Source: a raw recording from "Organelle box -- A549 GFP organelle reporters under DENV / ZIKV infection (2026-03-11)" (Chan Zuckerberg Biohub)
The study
Live A549 human lung adenocarcinoma cells, each well carrying one GFP-tagged organelle marker, were imaged in 3D every 6 h on a spinning-disk confocal, in two uninfected wells, a Dengue virus well and a Zika virus well. With this marker there are 9 Dengue fields (C5), 9 Zika fields (D5) and 17 uninfected fields (A5, B5).

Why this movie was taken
It is one field of Dengue well C5, part of a systematic collection and not chosen for what it shows. Left panel: GFP-tagged EDC4, a marker for P-bodies, as a maximum projection that may not span the cells' whole depth; gamma 0.7, the brightest parts can saturate. Right panel: label-free phase of the same field, one plane. 0.353 µm per pixel. Four frames, at 0, 6, 12 and 18 h after the first; filming began a few hours after virus was added, dose not given. No channel reports which cells are infected. Cells can move, divide or detach unseen between frames. Contrast is fixed across the set; no added correction for bleaching, drift or focus. Fields of one well may overlap and are not independent replicates.

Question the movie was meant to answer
Do the EDC4 signal, its distribution, or the cells' shape and number change over 18 h in the virus-exposed well, and how does this compare with uninfected and Zika wells?

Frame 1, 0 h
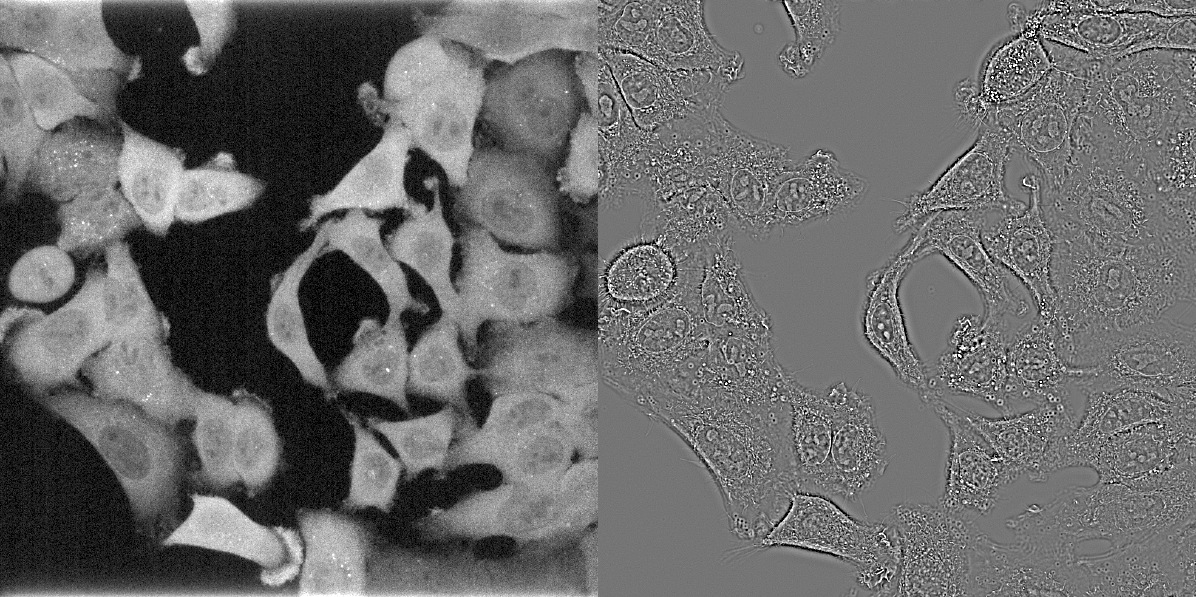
EDC4 is a scaffold of the mRNA-decapping machinery: it gathers DCP2 and other decay factors, so that deadenylated mRNAs lose their cap and are degraded by XRN1 [PMC13103063]. In cells generally, it exchanges between a soluble cytoplasmic pool and P-bodies, RNA-protein condensates that form and dissolve with the supply of untranslated mRNA. Dengue replicates its capped RNA in the cytoplasm on remodelled ER; in other work, West Nile virus shrinks P-bodies and lowers their number, and Dengue draws XRN1 and other P-body proteins to its replication sites [PMC5309953]. The experiment asks whether such changes appear here.

At this first time point, most tagged EDC4 is soluble, filling the cytoplasm with a haze. A minority of cells hold clear bright puncta, probably P-bodies; the richest are two adjoining flat cells at the left with weak haze. Many others show almost none. Nuclei are only slightly dimmer, with darker nucleoli; cytoplasm above and below could contribute to that nuclear signal in a projection. Total signal differs between neighbours, probably through unequal expression or cell thickness.

The A549 cells form incomplete epithelial islands covering about 60% of the field, with flat cells packed together and spindle-shaped ones bridging gaps. Ruffled protrusions at free edges suggest active migration. One rounded cell beside the left island has no nuclear outline and a dark bar across its middle that excludes EDC4, as condensed chromosomes would, so it is probably in mitosis. Nothing yet identifies infection, and early infection could look like this.

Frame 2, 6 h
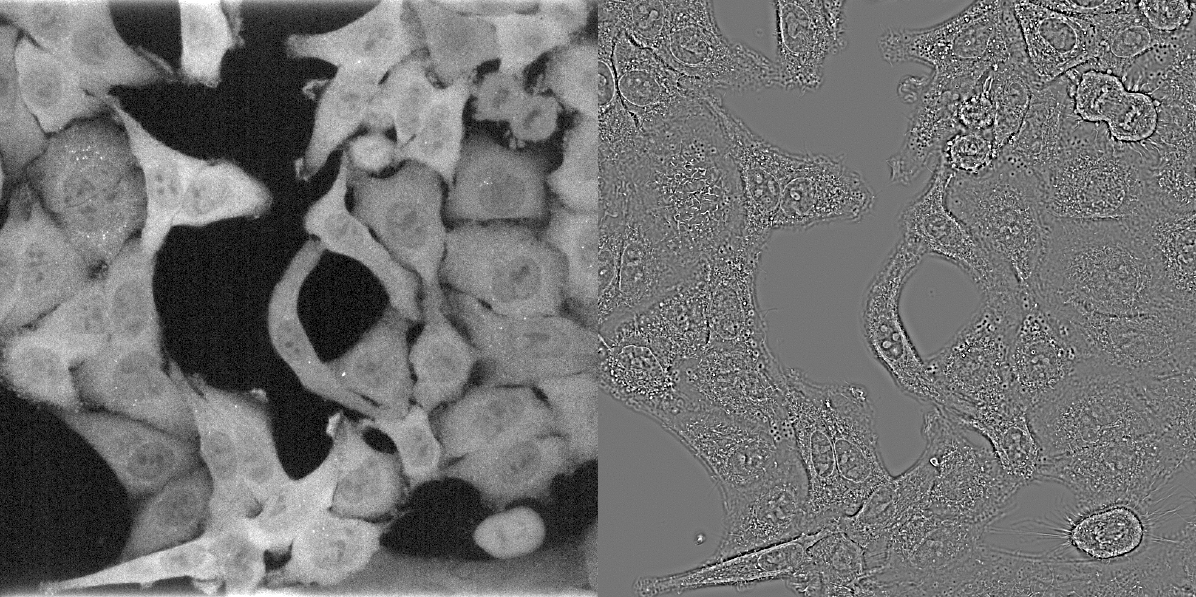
Over these 6 h the A549 cells migrate, spread and divide, raising cell cover from about 61% to 74%. Cells have moved into the lower gap and joined the two islands there, and flat neighbours fit together more closely. A slender cell still arches around one opening, whose area is unchanged.

The clearest event is a division caught in progress in the right-hand island. A rounded cell is pinched into two lobes by a cleavage furrow, each lobe carries a dark plate of condensed chromosomes that excludes EDC4, and retraction fibres still hold it to the substrate: late anaphase or telophase. No bright punctum stands out in it, as expected if P-bodies disperse in mitosis, which they do in other human cells [PMC3534667]. Another rounded cell on radiating retraction fibres has no clear nuclear outline and is probably earlier in mitosis. Two small, round, blebbing cells touching each other above the opening could be new daughters or dying cells. The cell that was round at 0 h is no longer round in its old place, so it may have finished dividing unseen.

EDC4 remains mostly soluble, but fewer bright puncta stand out. The two adjoining flat cells at left, divided by a thin seam, keep a cluster each, smaller than at 0 h, and a bright spot persists in a cell beside the opening, perhaps the same P-body. Lower untranslated mRNA, dilution by spreading, bleaching or a slight focus change could all thin them. Nothing here shows P-body assembly, and infection could still be early, sparse or without effect on this marker.

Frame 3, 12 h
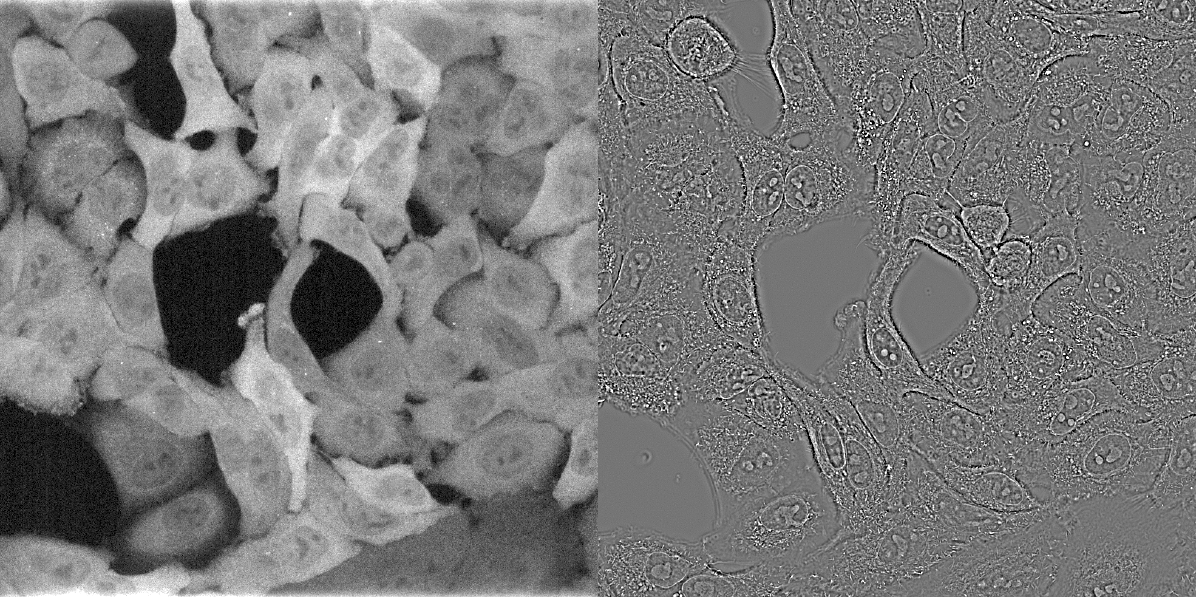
The A549 cells are closing the gaps in their sheet by spreading, migrating and proliferating, and now cover about 87% of the field. The upper gap has largely filled, the islands now meet above the central opening, and more small nuclei are packed into the upper right. The cell that was cleaving at 6 h is gone from its place, and flat cells with weak EDC4 haze lie there, probably including its respread daughters. The rounded cell on retraction fibres and the two small blebbing cells are no longer rounded either; flat cells occupy the blebbing pair's area too, so respreading daughters become likelier than death, though unseen movement is possible. Another rounded cell with retraction fibres, at the upper-left gap, has no nuclear outline and a thin dark line across its middle, as expected of a metaphase plate seen edge-on. Very thin or weakly expressing cells cover more of the lower-right area, with cell texture in phase but dim EDC4.

EDC4 remains mainly soluble, and bright puncta have become scarcer again. In the two adjoining flat cells at left, only a few remain, mostly in the lower cell; both cells are still interphase in appearance and the seam between them was there before, so division need not be invoked. A single bright punctum persists in the cell beside the opening, and a fainter one lies in the arching cell. Falling untranslated mRNA as the sheet settles, bleaching or focus could reduce visible puncta without any virus. Continued growth argues against widespread cytopathic damage, but not against infection.

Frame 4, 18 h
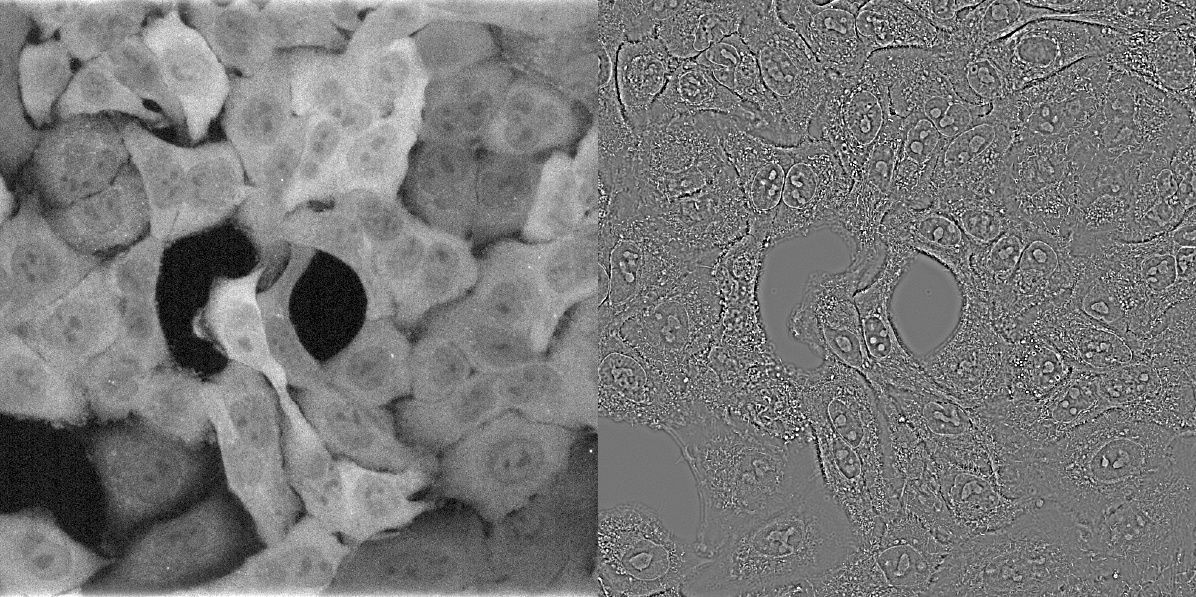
The A549 cells keep closing their sheet, now most clearly by migration, and cover about 90% of the field. The high-EDC4 cell below the central opening has moved its body and nucleus into the space, with a ruffled edge facing the free surface and a thin tail behind, as expected of actin-driven crawling with slow rear release; that opening loses nearly half its area. The adjoining opening, rimmed by the arching cell, shrinks by only about an eighth. The metaphase-like cell at the upper-left gap is gone; flat cells now occupy that area and the gap has nearly closed, consistent with its division and respreading, though that division itself was not seen.

EDC4 is still mostly soluble. Single puncta remain in the arching cell and its neighbour, but the left-hand pair has lost its last bright puncta and keeps only faint specks. Across the field the number of spots has levelled off at its low 12 h value, so P-bodies persist in few cells, with no sign of new assembly. A shift toward soluble EDC4, bleaching or focus could underlie the dimming. No widespread rounding, detachment or vacuole formation appears by 18 h, but sparse or non-cytopathic Dengue infection remains possible; this field alone cannot show a virus effect.

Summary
EDC4 supports mRNA decapping and exchanges between soluble cytoplasm and P-bodies, which grow or dissolve with the supply of untranslated mRNA. In this field most tagged EDC4 is soluble in all four frames, and only a minority of cells hold small bright puncta, probably P-bodies. Puncta are most numerous at 0 h, especially in two adjoining flat cells on the left, and thin out by 12 h; that pair keeps only faint specks at 18 h. The main change is in the epithelium. At 0 h the A549 cells form separated islands; by 6 h they bridge the lower gap, and by 12 h much of the upper gap. Cells keep dividing: probable mitoses at 0, 6 and 12 h show chromosomes as EDC4-free bars or lack a nuclear outline, and at 6 h one cell is caught cleaving, a chromosome plate in each half. By 18 h a high-EDC4 cell has crawled into the central space, trailing a thin tail, and only a few openings remain.

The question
The movie answers this partly. Cell cover rises from 61% to 74, 87 and 90%, through spreading, migration and division, without widespread rounding or detachment. Soluble EDC4 per covered area falls by about a tenth, within what bleaching or thinning could do. Visible puncta decline: the strictest spot count falls from 27 to 16, 9 and 7. This is not specific to Dengue. Spots per cell area also fell in both uninfected fields compared (about 80% in one, half in the other) and in both Zika fields; a second Dengue field gave a fall by one criterion and little change by another. Bleaching, focus or a shared culture response remain possible. A few vacuolated cells appear by 18 h in that second Dengue field and both Zika fields, but neither here nor in the two uninfected fields. Cytopathic effect could explain this, but so few fields and cells cannot establish it. Infection is unmarked, so no change can be credited to Dengue.

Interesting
1. Visible puncta favour cells with a weaker EDC4 haze, notably the left-hand pair at 0 and 6 h. An uninfected field and another Dengue field each contain a few dim-haze cells, with dark nuclei, packed with bright puncta in every frame. Such cells may partition more EDC4 into P-bodies, or bright haze may hide puncta elsewhere; either way infection is not required. Confidence is high for the pattern, low for the cause. Count puncta against soluble signal in unprojected stacks, with DDX6 or DCP1A staining.

2. Nucleoli look darker than nucleoplasm in many cells. Overlying cytoplasm alone would not readily outline nucleoli, so some tagged protein, or GFP cleaved from it, is probably nucleoplasmic. A nuclear pool of EDC4 acting in DNA repair has been reported in other cells [PMC5840268]. Confidence is moderate. Single z-planes, endogenous EDC4 staining and an anti-GFP blot would separate these possibilities.

3. The opening beside the arching cell holds its area, about 830 µm², for 12 h and loses only about an eighth by 18 h, while other gaps fill. Tension along its smooth rim, poor adhesion there or chance could hold it open. Confidence is high for persistence, low for mechanism. Image actin and myosin at shorter intervals, cut the rim by laser and stain the matrix.

